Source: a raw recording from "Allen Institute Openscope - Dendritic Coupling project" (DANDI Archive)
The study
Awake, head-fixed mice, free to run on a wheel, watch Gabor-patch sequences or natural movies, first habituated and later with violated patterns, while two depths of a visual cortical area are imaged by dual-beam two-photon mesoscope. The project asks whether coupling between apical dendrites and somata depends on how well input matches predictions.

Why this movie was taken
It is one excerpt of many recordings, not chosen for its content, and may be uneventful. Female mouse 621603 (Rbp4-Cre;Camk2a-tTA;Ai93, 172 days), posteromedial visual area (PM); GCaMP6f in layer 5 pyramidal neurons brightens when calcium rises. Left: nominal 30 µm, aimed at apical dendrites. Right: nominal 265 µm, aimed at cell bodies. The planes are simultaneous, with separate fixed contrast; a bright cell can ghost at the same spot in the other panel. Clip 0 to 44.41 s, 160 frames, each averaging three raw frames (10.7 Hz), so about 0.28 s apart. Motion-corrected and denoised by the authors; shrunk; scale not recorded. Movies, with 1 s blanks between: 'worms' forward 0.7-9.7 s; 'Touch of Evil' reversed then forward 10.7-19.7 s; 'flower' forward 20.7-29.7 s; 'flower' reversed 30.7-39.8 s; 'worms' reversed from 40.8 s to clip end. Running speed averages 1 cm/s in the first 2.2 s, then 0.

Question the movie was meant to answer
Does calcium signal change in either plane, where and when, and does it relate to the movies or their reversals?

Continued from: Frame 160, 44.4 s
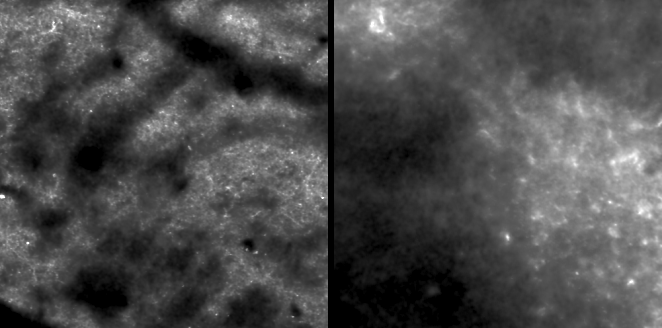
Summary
Layer 5 pyramidal neurons receive long-range input on apical tufts and more local and feedforward drive near their somata. Dendritic calcium spikes or backpropagating bursts can link the two. Here GCaMP6f showed sparse, asynchronous calcium transients in both planes, mostly lasting under about a second. The neuropil varied only by several percent, apart from a rise of about a tenth in the shallow plane near 3 s.

The largest shallow event, at 2.8 to 3.1 s, recruited many separated tuft branches just after walking stopped; smaller groups followed at 13.1, 26.3 to 26.5 and 33.5 s. Deep activity passed between small groups of compartments. Three deep sites fired repeatedly with an offset shallow branch: a body low in the bright zone at 1.4, 2.8, 8.7, 17.9, 28.8, 30.4 and 31.6 s; a process at the rim of the dim zone at 3.1, 20.1 and 42.5 s; and a small spot at 5.6 to 5.9, 21.8 and 25.4 s. Some calcium lasted longer: a shallow process beside the large vessel stayed bright for seconds, and a thick deep process peaked by 5.0 s and remained raised at 7.8 s. A ringed soma was active from about 5 to 8 s and burst at 24.3 s without visible tuft activity.

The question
The movie answers this partly. Calcium clearly changes in both planes, locally and briefly: the thick deep process is raised at 7.8 s, a deep spot and short shallow branches are bright at 21.8 s, and the low deep arc and its shallow process at 31.8 s.

It does not show a reliable relation to the movies or reversals. No onset, offset or blank produced a population-wide response. Repeating sites fired at many phases of the movies, and one fired in a blank. Branches active in reversed 'flower' at 33.5 to 33.8 s were not those active near the mirrored moment in forward 'flower'. The reversal within 'Touch of Evil' is untimed, each sequence appears once, and early walking overlaps the first movie, so content-specific responses remain possible. Coupling between planes is strongly suggested for the three repeating pairs, but no dendrite was traced between planes.

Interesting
1. The low deep body and its short shallow process rose together in all seven of the body's bursts, weak and strong, and their time courses matched closely (r about 0.9, well above time-shifted comparisons). A ghost would fall at the same spot, and this process lies well to one side. One neuron's trunk or soma and tuft is the likely cause, in keeping with the strong soma-tuft coupling seen in V1 (PMC6974354). I am confident of the pairing and fairly confident of the one-cell reading; a volume scan tracing the dendrite would settle it.

2. The ringed soma at 24.3 s fired strongly without a visible tuft response. Its burst may have failed to invade the tuft, as about 40% of somatic events weaken on the way in V1 (PMC6974354), or its tuft may lie outside the field. I am confident of the somatic burst, but not of uncoupling. Volumetric imaging along its trunk would test this.

3. Distant tuft branches became active together near 3.1, 13.1, 26.3 and 33.5 s, but mostly different branches each time. This could reflect shared long-range input to changing sets of neurons, or several wide tufts. I am sure of the coincidences but unsure of the cause. Repeated presentations with pupil and body tracking, and sparse labelling, would separate these.

